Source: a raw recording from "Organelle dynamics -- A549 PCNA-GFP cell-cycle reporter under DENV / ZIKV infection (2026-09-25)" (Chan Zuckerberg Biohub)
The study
The collection films live A549 human lung adenocarcinoma cells, endogenously tagged with PCNA-GFP, uninfected or infected with dengue or Zika virus, in 3D on the mantis correlative label-free and light-sheet microscope. Each condition has 33 fields from one well, seeded at 70,000 cells.

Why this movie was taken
It is one field of many from well C3 (dengue virus, MOI 5), not chosen for what it shows; it may be uneventful. Left panel: fluorescence, white = PCNA, a reporter of S-phase DNA replication foci. Right panel: label-free phase of the same field, one plane. No channel reports which cells are infected. 91 frames, 30 min apart, from 3 h to 48 h after infection, so virus addition is not filmed; 0.227 µm per pixel. Fluorescence is a projection that may not span the cells' full depth, reduced in size, shown with gamma 0.55 and fixed contrast; the brightest parts can saturate. Bleaching, drift and focus are uncorrected. Virtual-stain channels are not shown. Fields of one well may overlap and are not independent replicates. Uninfected (C2) and Zika (C4) movies share the layout.

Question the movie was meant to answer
In a dengue-treated well, what happens over time to the PCNA signal, and to the cells' shape, number, division and survival?

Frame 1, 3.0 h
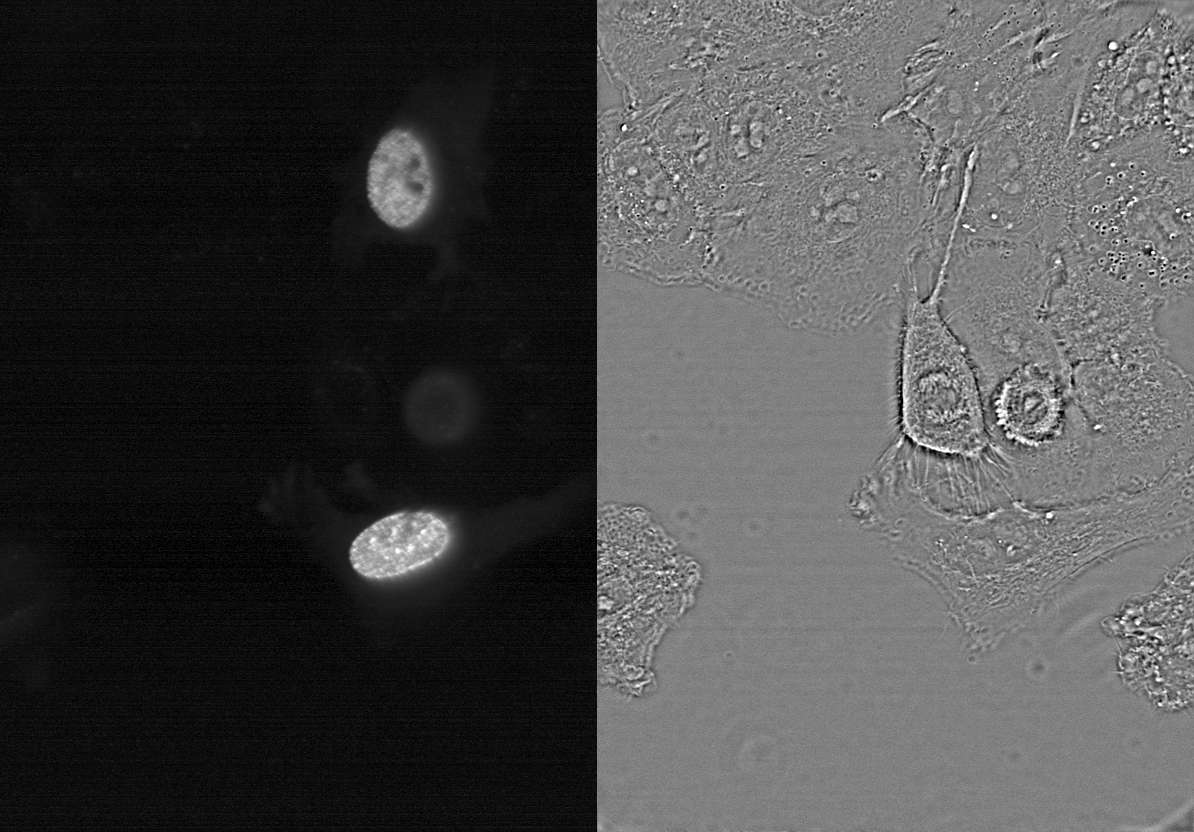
These are A549 lung epithelial cells, which grow as flat, adherent islands with thin, motile margins. PCNA is the sliding clamp that encircles DNA and holds polymerases at replication forks. It is spread through the nucleus in G1 and G2, gathers into foci during S phase, and disperses through the cell once the nuclear envelope breaks down. Dengue, by contrast, copies its RNA on remodelled ER membranes in the cytoplasm, so PCNA reads the host's cycle, not the virus. The experiment asks whether dengue exposure alters that cycle, or cell shape and survival; which cells are infected is unknown.

At 3 h the cells look largely healthy: an island with intact nuclei and nucleoli borders open substrate, though one cell holds many vesicles or droplets. The spread cell at its lower edge is replicating DNA, with foci across the nucleus and along its rim, suggesting mid S phase. The upper labelled nucleus is more finely textured around dark nucleoli, perhaps early S, but one frame cannot settle this. Between them two neighbours are probably dividing. A rounded cell with faint, diffuse signal and a central bar looks like metaphase, and a tapered cell drawn in on retraction fibres holds two parallel striated bands, as separating chromosomes would in anaphase. Most neighbours show almost no PCNA, probably because tagging is mosaic or they are quiescent; missed depth could contribute. Overt virus damage would not be expected this early.

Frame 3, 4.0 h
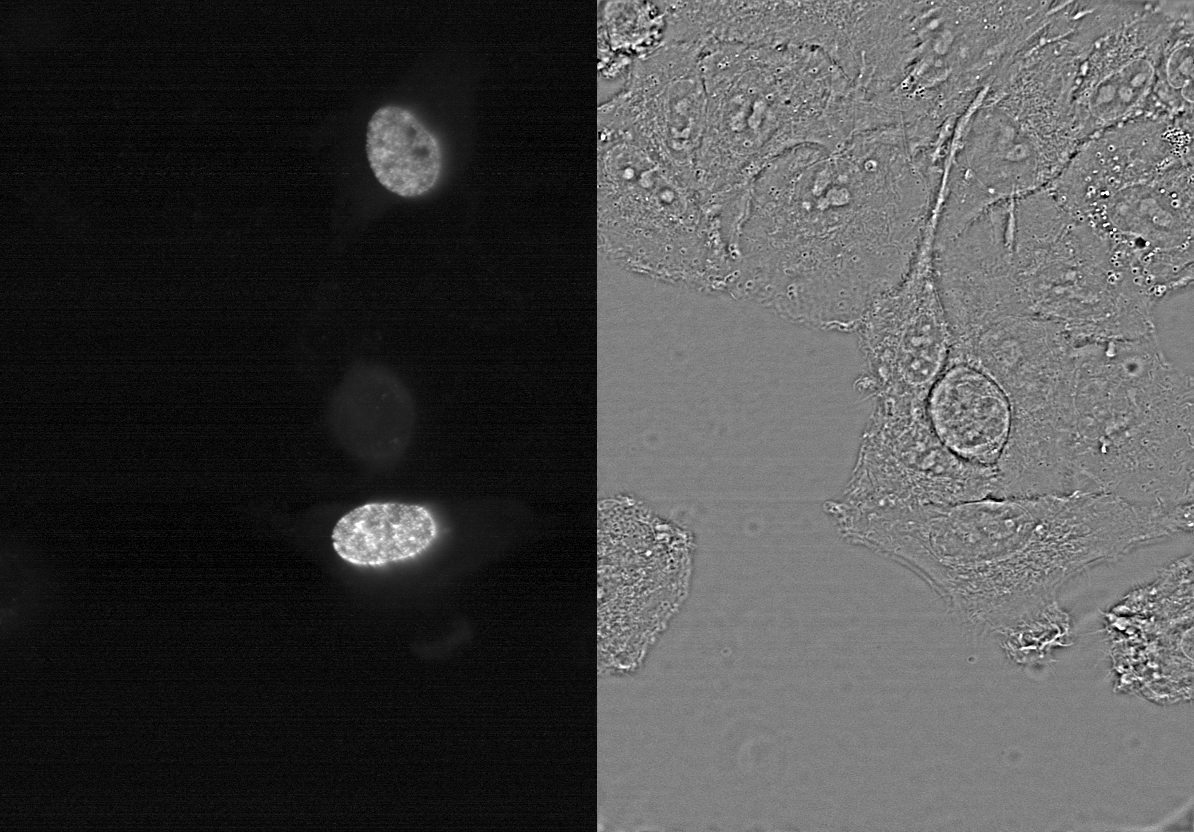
The tapered neighbour that was drawn in on retraction fibres at 3 h has finished dividing. It flattened by 3.5 h while keeping its long tail, and by 4 h two nuclei with nucleoli lie in the territory it occupied, which supports reading its paired bands as anaphase. An unlabelled cell can therefore complete mitosis here within an hour.

The rounded cell is still mitotic, or is leaving mitosis abnormally. It holds a plate-like bar at 3.5 h, which supports metaphase, then by 4 h becomes a larger, smoother oval. Its PCNA stays faint and spread through the whole cell, with no nucleus re-concentrating it and no clear pair of daughters. Elongation for anaphase is possible, as is slippage without division; one label-free plane cannot decide.

The lower cell is still in S phase: its PCNA foci remain dense across the nucleus and along the rim, where late-replicating chromatin often lies, and some look coarser, perhaps as later domains start firing. The upper nucleus stays finely textured, so early S remains unproven.

The S-phase cell now ruffles at its free tip, where thicker cytoplasm probably explains the faint PCNA patch. Nothing here needs dengue to explain it.

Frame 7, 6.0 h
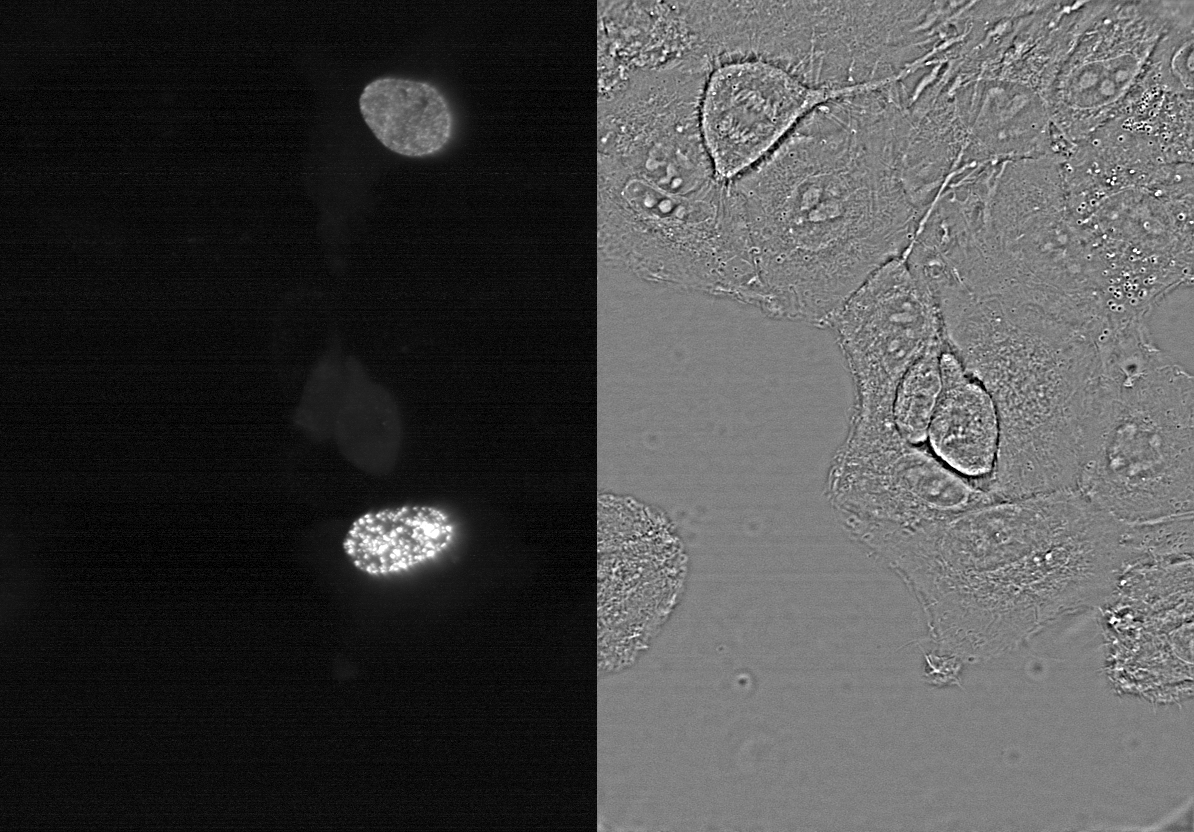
The replicating lower cell is moving from mid into late S phase. Its fine, crowded PCNA foci give way steadily to fewer, larger and brighter spots, as expected when late-replicating heterochromatin domains fire in clusters. Replication is therefore progressing normally so far. The upper nucleus keeps its fine PCNA texture, which becomes slightly more granular while the nucleus enlarges and dims and its nucleolar gaps grow less distinct. That favours early S phase, although the larger nucleus, focus and bleaching may all contribute to the dimming.

The formerly rounded cell spreads into a spindle shape by 4.5 h, shows two overlapping nuclear territories by 5.5 h, and at 6 h is two bodies separated by a cleft. The larger body is compact again and holds a bar-like band, so it may still be in mitosis; slippage, a delayed division and overlapping daughters all remain possible. The faint signal still fills the cytoplasm without concentrating in nuclei, so my earlier reading of dispersed PCNA is doubtful; it may be mostly autofluorescence.

Near the top of the island, a flat cell contracts abruptly between 5.5 and 6 h around a band, leaving retraction fibres and a long tail. Mitotic rounding is the likelier reading.

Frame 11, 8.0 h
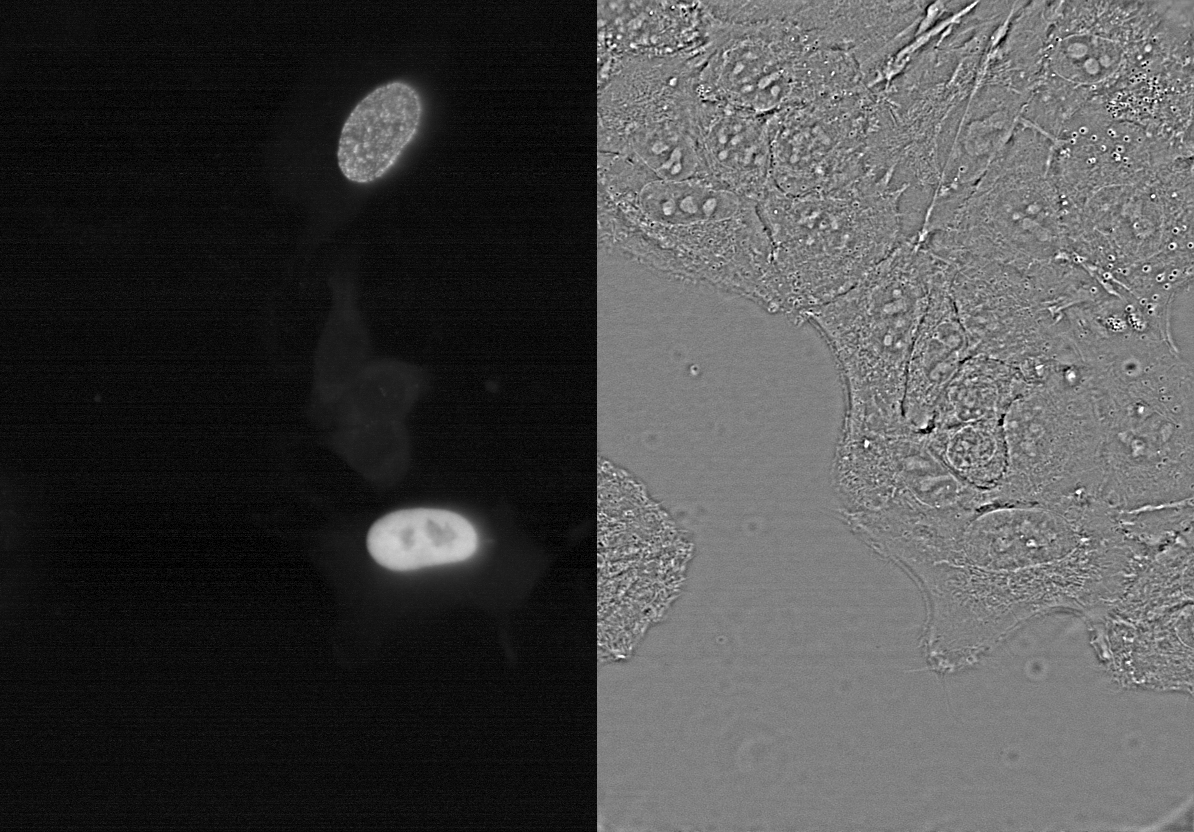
The lower cell finishes DNA replication and enters G2. Its PCNA foci fall to a few large late-replicating clusters at 6.5 h and specks at 7 h, then essentially vanish by 7.5 h. The clamp is probably unloaded from finished DNA and spreads through the nucleoplasm, so the nucleus turns uniform around dark nucleoli. The upper nucleus now shows distinct fine puncta and a beaded rim, so it is in S phase and may be reaching mid S.

The larger of the two faint bodies, which held the bar at 6 h, splits into two rounded cells by 6.5 h, making a trio whose lower two members have nuclei by 7 h. A daughter born after 3.5 h could hardly replicate and divide again so soon. The trio therefore more likely comes from one prolonged or three-way mitosis, though a second, overlapped faint cell cannot be excluded.

Two other cells round up in turn, at 6.5 and 7 h, each around a plate-like bar, and flatten within half an hour, as the cell near the top of the island did after 6 h. Extra nuclei near some of these sites favour rapid mitoses, although no cleavage was caught. No cell visibly dies, and dengue is not visibly blocking the cycle here.

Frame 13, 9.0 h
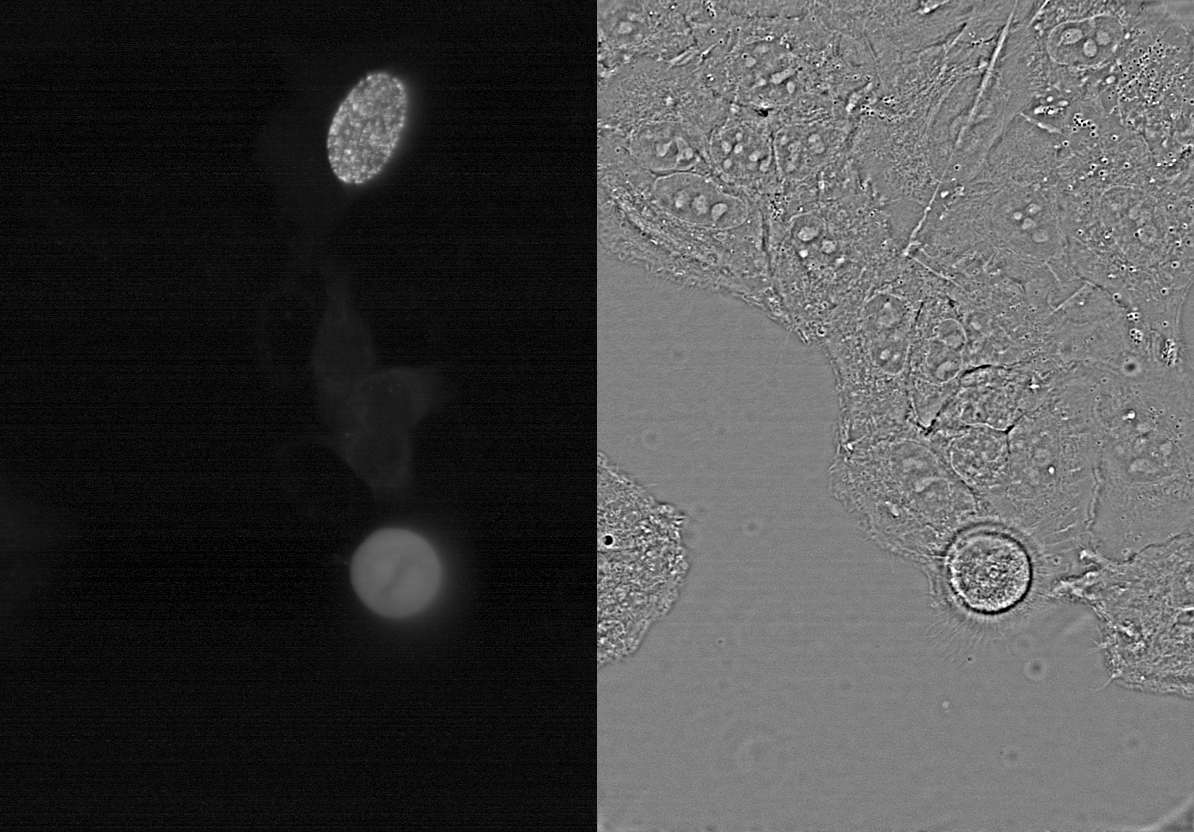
The lower cell goes from G2 into mitosis within an hour. At 8.5 h it is still spread, but its nucleus turns mottled and its nucleolar gaps lose their sharp edges, probably prophase chromatin condensing and excluding PCNA. By 9 h the nuclear envelope has broken down: PCNA fills the whole rounded cell and dims as it dilutes, leaving an oblique dark bar where the aligned chromosomes exclude it, a metaphase plate seen edge-on. Rounding makes room for the spindle, while fine retraction fibres keep the cell anchored where it had spread.

About 1.5-2 h separates the loss of its replication foci from metaphase. That is close to the roughly 2 h G2 measured in HeLa cells from the last PCNA focus to envelope breakdown (PMC3447815), so there is no sign of a checkpoint arrest, though whether this cell is infected is unknown.

The upper nucleus is now clearly in S phase, its PCNA gathering into brighter, more discrete foci, probably mid S. The faint trio stays far dimmer than this dispersed mitotic PCNA, so it contains little tagged protein, if any.

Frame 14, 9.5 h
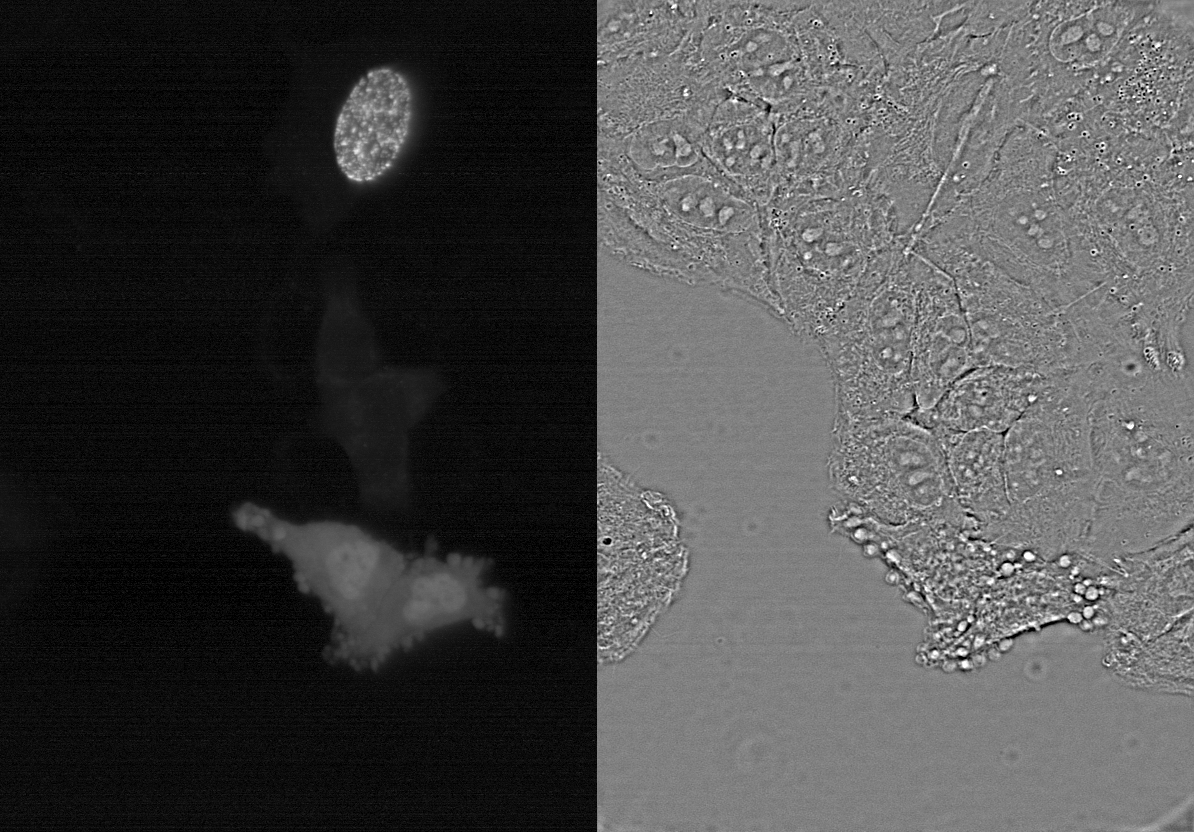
The lower cell has left mitosis and rebuilt two nuclei within 30 minutes of metaphase, so its chromosomes separated without a prolonged arrest. PCNA is now somewhat brighter in two compact nuclei than in the cytoplasm around them: nuclear envelopes have re-formed and import has begun, but much of the clamp has yet to return. The left-hand nucleus is rounded, whereas the right-hand one is already notched into lobes, so its shape was set as it re-formed. Small dark patches inside are probably re-forming nucleoli or chromatin still condensed. Cytokinesis is probably done or nearly so, although the border between the daughters is indistinct.

The daughters are already flattening back along the island's edge, with blebs crowding their margins. Blebbing is common as cells respread after division, when cortical tension is high and membrane attachment uneven. Apoptosis can look similar, but spreading and nuclear import argue against it. This speed makes the earlier brief roundings more plausible as uncaught mitoses.

The upper nucleus continues S phase, its PCNA foci more discrete. The faint trio remains without nuclear enrichment, unlike these new daughters.

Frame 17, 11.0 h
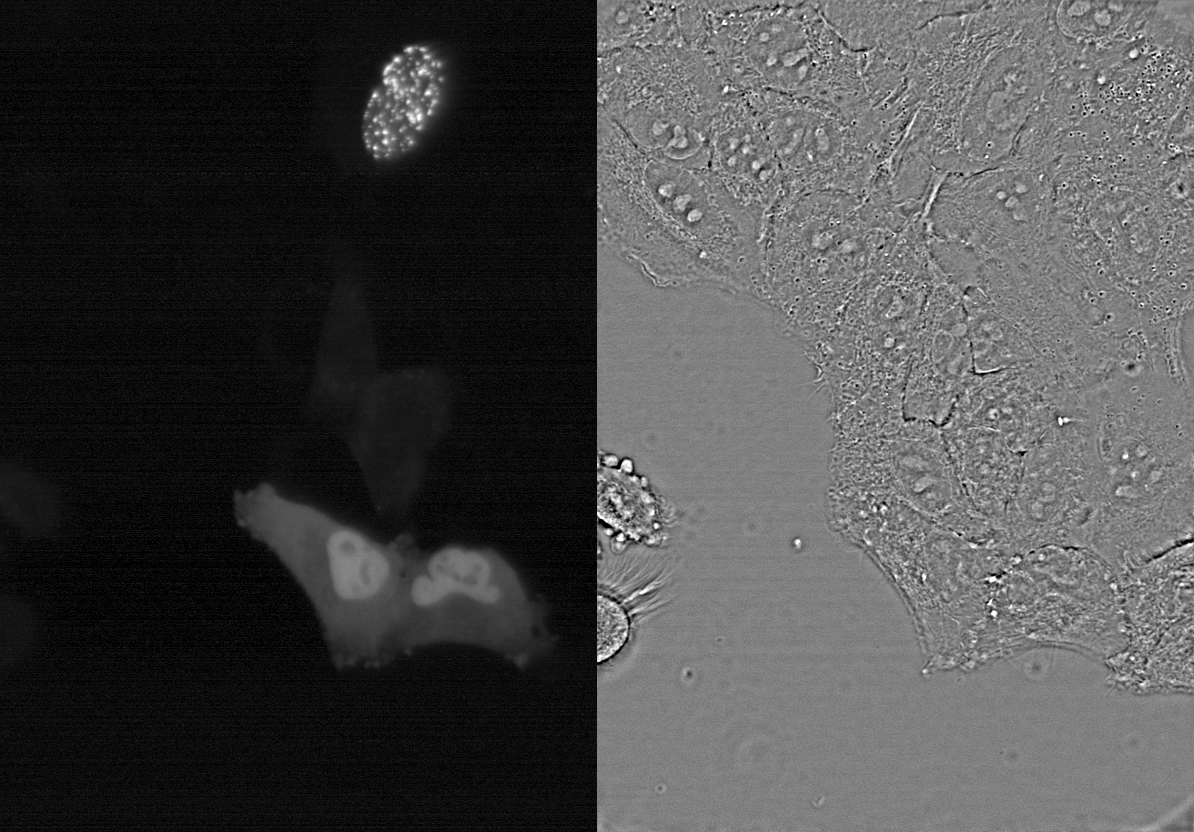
The two daughters are settling into early G1. Their blebs subside, first in the left-hand daughter, as both flatten into smooth-edged cells, consistent with post-mitotic respreading rather than apoptosis. PCNA becomes more concentrated in their nuclei as import continues, but much remains in the cytoplasm and no replication foci form. Dark nucleoli or dense chromatin now stand out. The right-hand nucleus is strongly lobed; it could be a normal nucleus still rounding out after mitosis or the result of uneven chromosome segregation.

The upper nucleus moves from mid toward late S phase, its dense PCNA puncta resolving into fewer, larger, brighter clusters. This repeats the order seen in the other labelled cell and gives no sign of a replication block.

Across the open gap, a flat patch splits along a cleft at 10.5 h, then retracts abruptly into two bodies by 11 h. They are probably separate neighbours: the smooth, round one with long retraction fibres may be entering mitosis, while the blebbing one could be contracting, dividing or dying.

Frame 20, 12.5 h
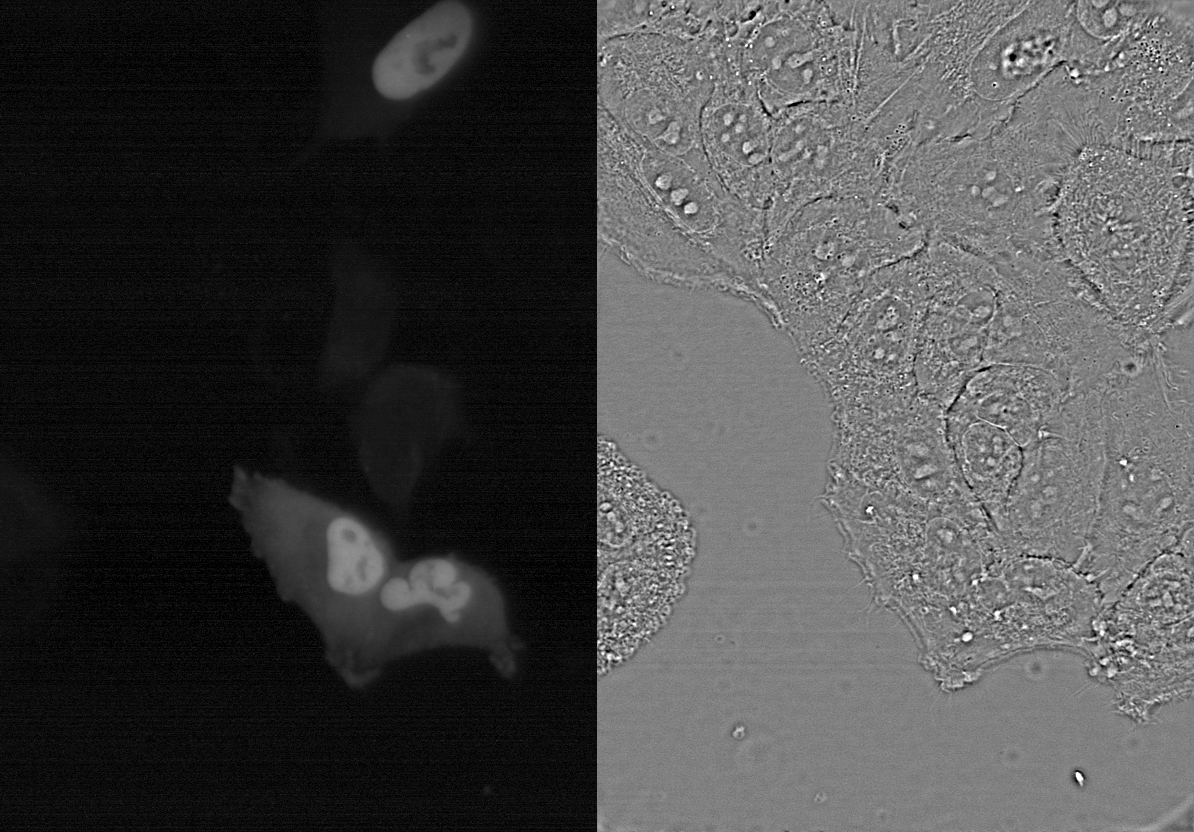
The upper cell finishes DNA replication and enters G2. Crowded PCNA clusters at 11 h give way to a nearly uniform nucleus with only a few specks at 11.5 h; two remain at 12 h and one at 12.5 h, probably the last late-replicating sites. The clamp has mostly been unloaded from finished DNA into the nucleoplasm, leaving a dark nucleolar gap. Both well-labelled cells have therefore reached the end of S phase without visible arrest.

The two daughters remain in probable G1, with PCNA more concentrated in their nuclei and no foci. The right-hand nucleus becomes more deeply lobed, which weakens the idea that it was simply rounding out and favours a lasting defect in its shape.

Across the gap, the contracted bodies respread by 11.5 h into a granular sheet, so the blebbing one was not dying. Deep in the island, a cell contracts by 12.5 h around a central, radiating texture, possibly chromosomes in prometaphase. A rough fragment appears over different cells in turn, probably drifting dead-cell debris; beneath it, the upper nucleus stays intact.

